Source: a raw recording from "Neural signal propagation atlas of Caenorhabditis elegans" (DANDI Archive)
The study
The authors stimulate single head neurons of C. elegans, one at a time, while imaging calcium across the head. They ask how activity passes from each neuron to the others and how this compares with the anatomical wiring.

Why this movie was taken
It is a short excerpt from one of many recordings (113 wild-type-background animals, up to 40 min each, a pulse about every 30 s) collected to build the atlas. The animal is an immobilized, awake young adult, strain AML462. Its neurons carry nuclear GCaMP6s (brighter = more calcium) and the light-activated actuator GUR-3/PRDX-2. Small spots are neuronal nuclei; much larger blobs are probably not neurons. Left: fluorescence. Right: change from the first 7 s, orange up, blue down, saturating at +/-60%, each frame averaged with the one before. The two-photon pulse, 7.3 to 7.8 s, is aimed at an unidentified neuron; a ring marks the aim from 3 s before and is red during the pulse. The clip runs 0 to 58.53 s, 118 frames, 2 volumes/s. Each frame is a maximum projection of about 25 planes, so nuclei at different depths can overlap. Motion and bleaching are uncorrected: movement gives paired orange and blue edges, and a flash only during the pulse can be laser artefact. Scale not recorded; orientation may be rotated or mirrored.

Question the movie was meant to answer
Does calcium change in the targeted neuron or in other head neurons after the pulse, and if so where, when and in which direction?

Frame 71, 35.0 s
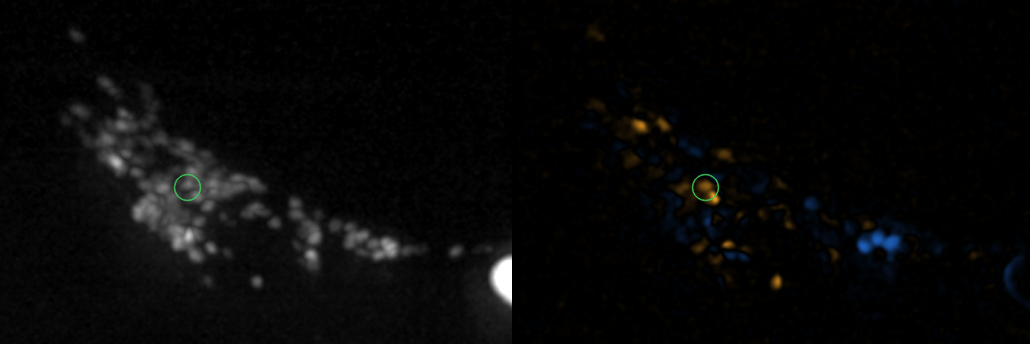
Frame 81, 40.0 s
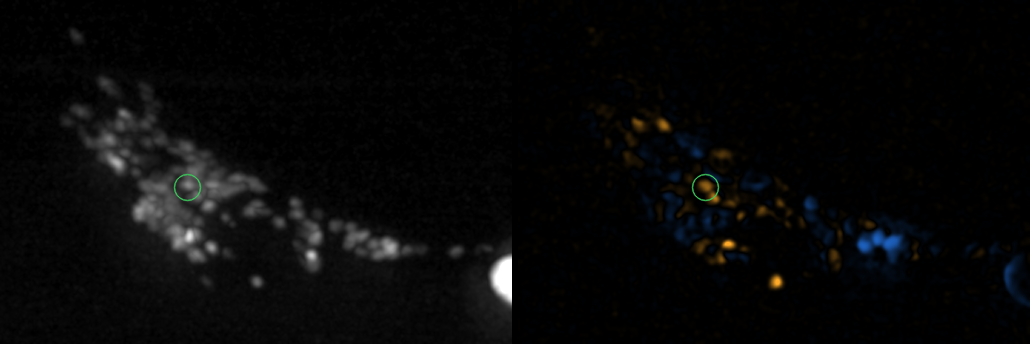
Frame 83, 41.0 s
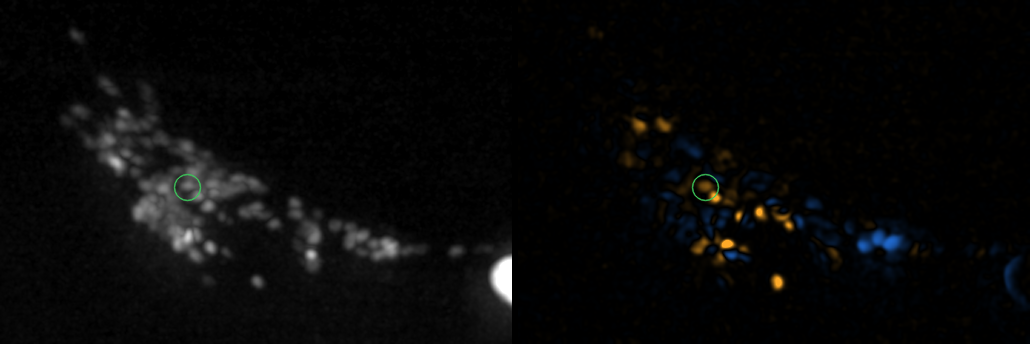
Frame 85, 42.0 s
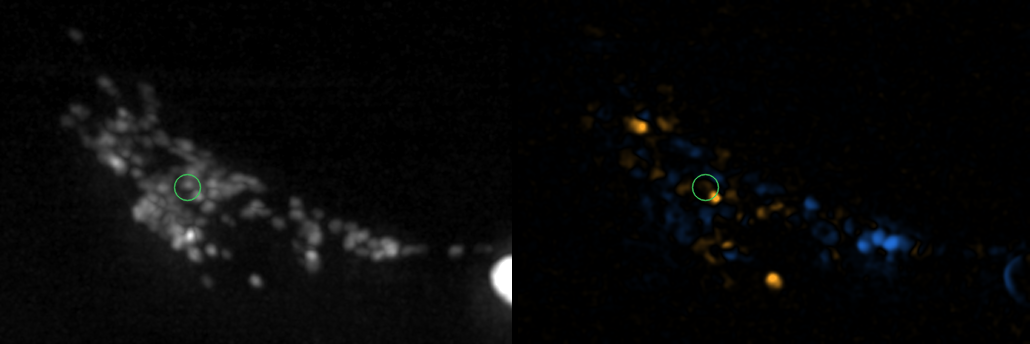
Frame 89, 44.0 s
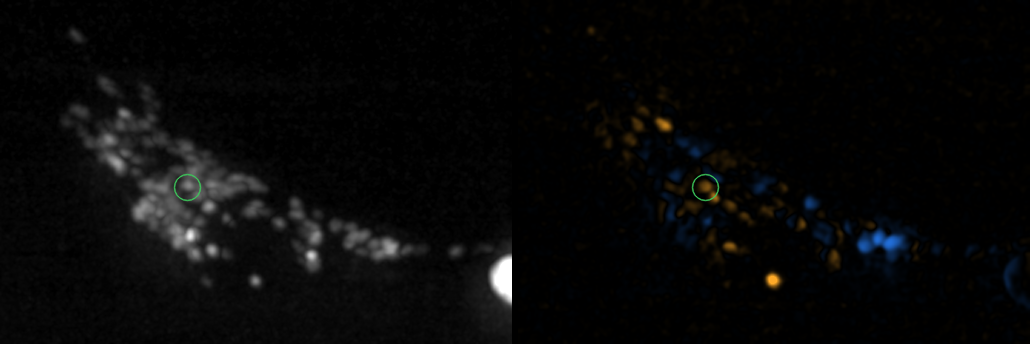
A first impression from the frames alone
The isolated neuron's calcium steps up around each of the three local tissue movements. Seen: this nucleus steps from about 25% to 50% above baseline at 34.5 to 35 s, jumps again from 39.5 s to about double its starting brightness by 42 to 44 s, and surges again at 53.5 to 55 s after sagging. The tissue around the gap moves at 35, 39.5 to 41.5 and 52 to 54 s. The notes treat the surges and the movements separately, but all three coincide within a second or two. The brightness outlasts the movement: it is still climbing at 42 to 44 s and stays high at 54.5 to 55 s after the tissue has settled, and the spot stays compact without a dark partner. Displacement alone therefore explains it poorly. Inference: the cell could drive the contraction, sense it, or share a command with the muscle. The first step seems to begin just before the movement and the last surge follows its start, so the order is not fixed. Three coincidences in one animal could be chance, or a change in depth could favour this nucleus.

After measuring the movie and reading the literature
One neuron brightens with each local tissue twitch
In one immobilised worm, one isolated nerve cell nucleus (1 of 51-62 measured) became brighter at each of three small tissue movements near it and stayed bright for seconds after the tissue returned, but whether the cell causes, senses or merely accompanies the movement is untested.

What could not be tested comes first: there is no depth-resolved tracking, calcium-independent channel, cell identity, silencing or longer recording here. Cause and mechanism are therefore untested.

Worms in these recordings are drugged and wedged, but the pharynx, the muscular throat, still contracts and tugs on the brain; the source paper handles this as a tracking nuisance. The first reader noticed that one isolated nucleus across the gap from the ventral cord brightens around three local tugs. Measurement confirms it in 3 of 3 movements, for 1 of 51-62 nuclei, in one worm.

The nucleus sits near 1.25 times its starting brightness, steps to 1.53 at 34.5 s and 1.96 at 39.5 s, falls back to about 1.65, and steps to 2.06 at 53 s. Tissue around the gap moves near 35, 40-41 and 52-53.5 s. The first movement is weak: three nuclei in one frame, lost at a stricter threshold. No other nucleus steps clearly at all three, and this one makes no upward step above 0.15 elsewhere.

Displacement in the image plane is a poor explanation. The tissue returns, yet the nucleus stays as bright or brighter (1.88 then 2.12; 2.04 then 2.09), its width is constant and its neighbours are flat. Projection could still contribute: in another worm the isolated neuron M5 brightened by a quarter for two frames during a tug, and a drop from 2.23 to 1.60 in one second here is fast for nuclear GCaMP6s. Averaging applies only to the right panel, which was not used. The short excerpt limits the count to three.

Other results count against the reading. Brightness already climbs from 20 s, and a smooth cubic fits the first two steps almost as well; the third is clearly a step. Allowing any nucleus to win, chance is 0.003-0.006, but rigid time shifts give 0.057. None of five other movies repeats it, though only two could be scored; M5 in one fell at a late movement. Driver or sensor is unresolved: the step leads, coincides and lags in turn.

The best reading is a neuron, perhaps pharyngeal, active with slow local contractions. Its place loosely resembles labelled M5 in rec_16073038. Coupling of pharyngeal neurons to contraction is known: M3 fires when the muscle contracts, M1 drives sustained contraction, while NSM ignores pumping. What remains new is only a seconds-long calcium step in an unidentified cell. The full 40 min recording, tracked in 3D with NeuroPAL, would settle whether it is real.

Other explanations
1. Depth, sampling or projection artefact (about 15%). For: each frame is a maximum over about 25 planes with no reference channel; in rec_16073038 M5 brightened about 25% for two frames during a movement at frame 35 and fell back; here the fall from 2.23 to 1.60 in 1 s at 44-45 s is fast for nuclear GCaMP6s, and frame-to-frame scatter grows from 0.08 to 0.15. Against: brightness persists after the tissue returns in x and y, six neighbours are flat, width is constant, and residual brightness in frames 1-68 does not follow position (r 0.08). A lasting shift in depth of this one nucleus cannot be excluded.

2. Chance alignment of a spontaneously active or ramping neuron with three twitches (about 30%). For: n = 3; rigid-shift p 0.057; smooth cubic nearly as good for the first two steps; E1 movement weak; no repeat in other movies. Against: look-elsewhere p 0.003-0.006 and no upward step away from events.

3. Sensor rather than driver (a reading within the best explanation). For: E3 lags; M3 precedent. Against: E1 leads.

4. Laser pulse at 7.3 s: unlikely for steps 27 s later; could underlie the slow rise, untested.

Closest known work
Nearest opened: PMC4791602. M3 pharyngeal motor neurons fire in response to pharyngeal muscle contraction, inferred from electrical P spikes. Same: a pharyngeal neuron coupled to contraction. Left as new: a calcium step lasting seconds, in an unidentified cell, at slow contractions; shown 3 times in one animal.

PMC8331187 (opened): M1 controls spitting with sustained local contraction and calcium in pm3 muscle. Differs: light-evoked, anterior pharynx.

PMC12425002 (opened): NSM is not activated by the motor act of pumping, a counterexample for one cell.

PMC2375884 (abstract only): an NSM process likely proprioceptive, from anatomy.

PMC6010301 (abstract only): SMDD senses stretch from head muscle contraction; a non-pharyngeal neuron.

PMC10632145 (opened): same dataset; contraction noted only as deformation.

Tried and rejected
TV-L1 optical flow timed out without output; replaced by ILK flow. Whole-field motion z-scores caught only the third event; counting coherently moving nuclei recovers all three only at thresholds near 2 px. Flow in rec_16073174 failed (apparent shift about 12 px, alternating frames). The first run timed out on rec_16073272 and was redone. The n254 tracker hopped between nuclei and was not used. Bleaching cannot give a rise; nuclear brightness stayed within the display range; frame differences show no frozen frames. Searches for calcium in M5, I6 or other terminal-bulb neurons during contraction gave no direct match; whole-brain papers on feeding-encoding neurons did not surface, so prior reports there may be missed.

